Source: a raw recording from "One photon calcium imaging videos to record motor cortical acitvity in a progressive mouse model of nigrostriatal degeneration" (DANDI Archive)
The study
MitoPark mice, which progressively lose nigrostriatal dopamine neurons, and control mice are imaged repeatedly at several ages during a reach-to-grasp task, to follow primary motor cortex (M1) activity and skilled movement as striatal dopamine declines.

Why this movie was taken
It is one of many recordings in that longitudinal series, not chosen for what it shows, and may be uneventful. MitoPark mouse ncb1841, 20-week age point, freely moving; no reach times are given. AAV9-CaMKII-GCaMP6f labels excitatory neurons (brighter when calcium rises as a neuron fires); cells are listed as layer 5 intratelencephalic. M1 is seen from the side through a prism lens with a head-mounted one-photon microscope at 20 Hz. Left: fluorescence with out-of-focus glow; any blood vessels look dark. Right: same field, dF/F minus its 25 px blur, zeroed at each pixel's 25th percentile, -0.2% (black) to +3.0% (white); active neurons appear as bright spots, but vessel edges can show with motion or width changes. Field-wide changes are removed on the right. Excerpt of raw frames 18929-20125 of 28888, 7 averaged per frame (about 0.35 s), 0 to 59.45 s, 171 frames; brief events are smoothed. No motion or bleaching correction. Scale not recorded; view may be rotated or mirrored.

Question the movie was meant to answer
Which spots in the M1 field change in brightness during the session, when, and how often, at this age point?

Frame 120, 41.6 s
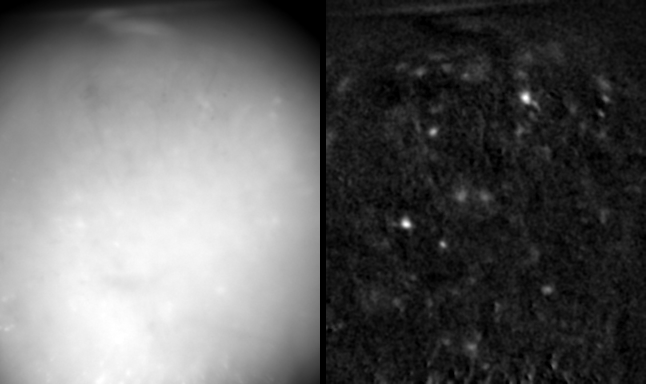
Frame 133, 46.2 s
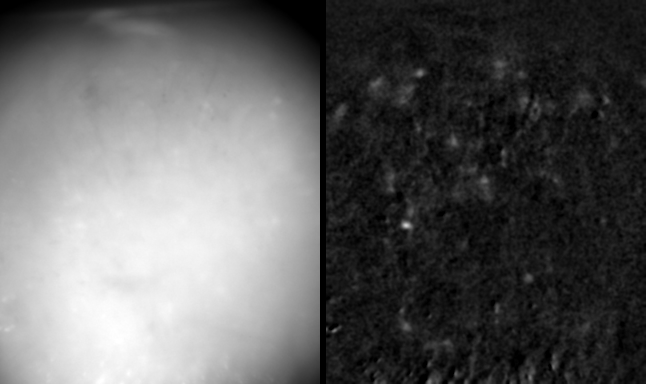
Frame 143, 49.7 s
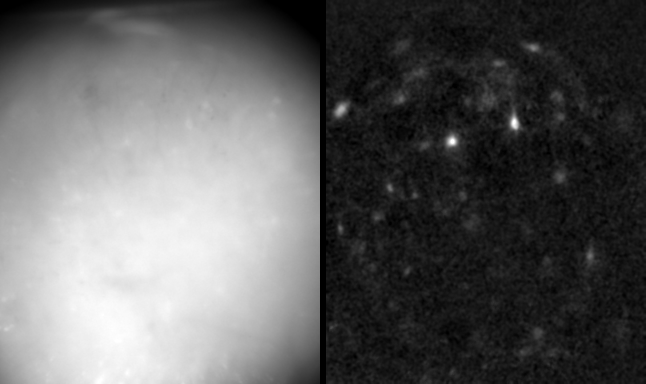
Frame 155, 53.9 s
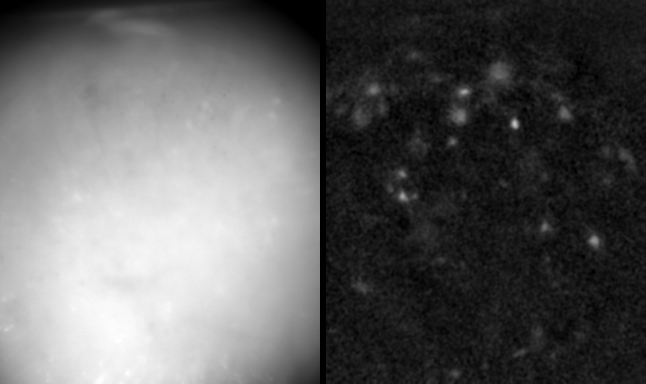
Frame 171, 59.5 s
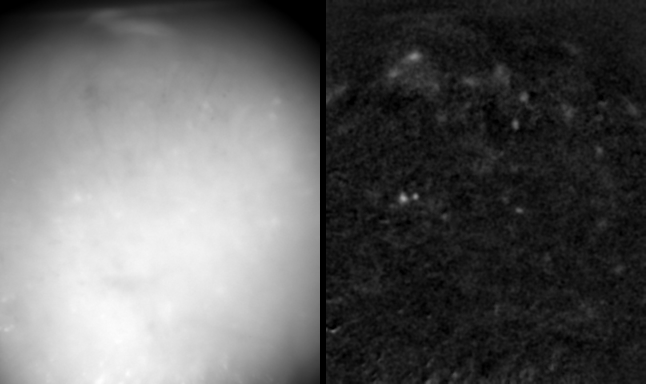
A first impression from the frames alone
One neuron's process lights in its first bout but not in its second, although the soma is bright in both. The notes stress that soma and process rise and fall together. In the first bout the process is visible when the soma is still modest (49.0 s), at its brightest (50.7 s), and still at 52.5 s, with a diffuse patch beside it. In the second bout the soma is again strong at 56.0 s, but no comparable process is visible then, or at 54.2 and 57.7 s, and the patch beside it is largely absent. The ratio of process to soma signal therefore seems to differ between bouts. If the process is this cell's apical dendrite, the first bout may have included stronger dendritic input or better spike back-propagation, and the second mainly somatic drive. Alternatives are a small focus change (streaks are present at 56.0 s), a process belonging to another cell, or out-of-focus neuropil that made the process visible only in the first bout.

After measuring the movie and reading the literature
Dendrite-like process is faint, not absent, later
A thin process attached to one motor cortex neuron looks lit in its first activity bout and dark in its second, but the part nearest the cell body faintly relights in the second, and the difference can be explained, though not proved, by the process fading faster than a cell body that was still bright from before.

First, what could not be shown. The decisive tests, sparse labelling and 20 Hz raw traces, were unavailable, so dendrite identity and calcium clearance are untested. In this one cell the hysteresis test is only partly robust: the near-ridge ratio falls from rise to decay in bout 1 by 0.059 (null SD 0.019), but by 0.034 (0.032) using only the flank away from the diffuse patch, and the far ridge shows none then.

The stills suggested a process that lights in bout 1 and not in bout 2. The soma is clipped in the right panel and no still showed the second peak. In the unclipped left panel the near process is present at that peak: 0.275, reached by 0 of 14 displaced ridges, or up to 2 of 14 with other flanks. The far process is not reliably detected (0-8 of 14). Relative to the soma it is weaker than in the first rise by 1.7 null SD (near) and 2.3 (far). So the observation is partly right: fainter, not absent.

The soma had not returned to baseline, falling from 3.24% only to about 1.2% before rising to 2.49%. Per unit of new soma signal, the process gives 0.134±0.027 then 0.158±0.079 near, and 0.080±0.015 then 0.075±0.043 far. No difference is detected, but a halving would be missed.

A process that fades sooner than its soma would produce this. Among 10 other soma-process pairs, 9 have a higher ratio in the rise than the decay; 6 exceed every displaced ridge, three do not, and one goes the other way. The six include one in a control mouse, so dopamine loss is not required. Filtered models predict the held-out frames better than an instantaneous one, but all over-predict them, and the bout-2 peak is about 1.2 null SD below prediction. This leaves room for a real fall in dendritic signal, which I cannot exclude.

Focus change is not shown: soma area is 54 px at frames 159-160 and 52 px at 149-152. The patch is truly bout-1 only and peaks after the soma; it strengthens the impression and biases flank subtraction, but the near process also brightens without it in two earlier bouts.

Processing: averaging seven frames blurs both compartments alike and cannot make one fade faster. Blur subtraction, clipping and still selection can exaggerate absence, and the prism view overlays out-of-focus light. The one-minute excerpt holds only two large bouts.

The source preprint (PMC13252005) extracts cell traces; the passages searched contain no dendritic analysis. Slower somatic kinetics are stated in PMC6974354. Little is new.

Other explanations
(1) A real fall in dendritic drive or back-propagation: bout 2 is slightly below the kinetic prediction, the far ridge is not reliably seen, and increments cannot exclude a halving. Not needed, not excluded; about 0.12.
(2) Patch/neuropil: bout-1 only; it adds to the visual impression and distorts flank-subtracted ratios. But the process rises in frames 140-144, before the patch peak, and the near ridge brightens at frames 83-86 (0.186, null maximum 0.081) and 11-13 (0.177, null maximum 0.144) without the patch. As main cause about 0.13.
(3) Focus or lateral shift: shifts at most 0.9 px over the movie, about 0.1-0.35 px at frames 158-164; soma half-maximum area is 54 px at 159-160 and 52 px at 149-152. Depth-specific defocus of a thin process remains possible; about 0.1.
(4) Process of another cell: the correlation across four bouts argues against it; about 0.05.
(5) Display clipping and still selection explain why it seemed wholly absent; they act with the main explanation.

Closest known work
PMC6974354 (opened): two-photon GCaMP6s of layer 5 soma, trunk and tuft in awake mouse V1. Same: high soma-dendrite coupling, and 'rise and decay kinetics of calcium events were slower in the soma than in the dendrites', with a warning about compartment decay times. It also reports about 40% of somatic events attenuating toward the tuft, which covers the bout-difference reading. Different: V1, GCaMP6s, two-photon, identified dendrites, no dopamine loss. It cites Beaulieu-Laroche et al. 2019 and Kerlin et al. 2019, neither opened (the first not found). PMC9795003 (opening only): signals develop faster in dendrites of cultured hippocampal neurons. PMC13252005 (passages opened): no dendritic analysis found. What is left as new: only that the kind of effect can be glimpsed in one-photon prism recordings of motor cortex, a new setting rather than a new fact.

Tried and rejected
Right-panel soma measures rejected for clipping. First ridge line missed the process slightly and was refined by eye on bout-1 images, which may favour bout 1. First automatic search for pairs returned nothing, rerun. Of 16 candidates 11 were kept, including the target (peak correlation at least 0.5); the five dropped include two that showed the opposite or no ratio (main 107,168: rise 0.012, decay 0.120; other5 151,218: -0.014, 0.083), other6 (near zero in both) and two other2 cells with rise above decay. Frame-wise SEMs not used as significance, frames being autocorrelated. An earlier statement of a 1 s against 2 s decay is withdrawn: a check shows the constants are not determined. An earlier statement that the ratio halves within bout 1 is narrowed: it depends on flank choice.

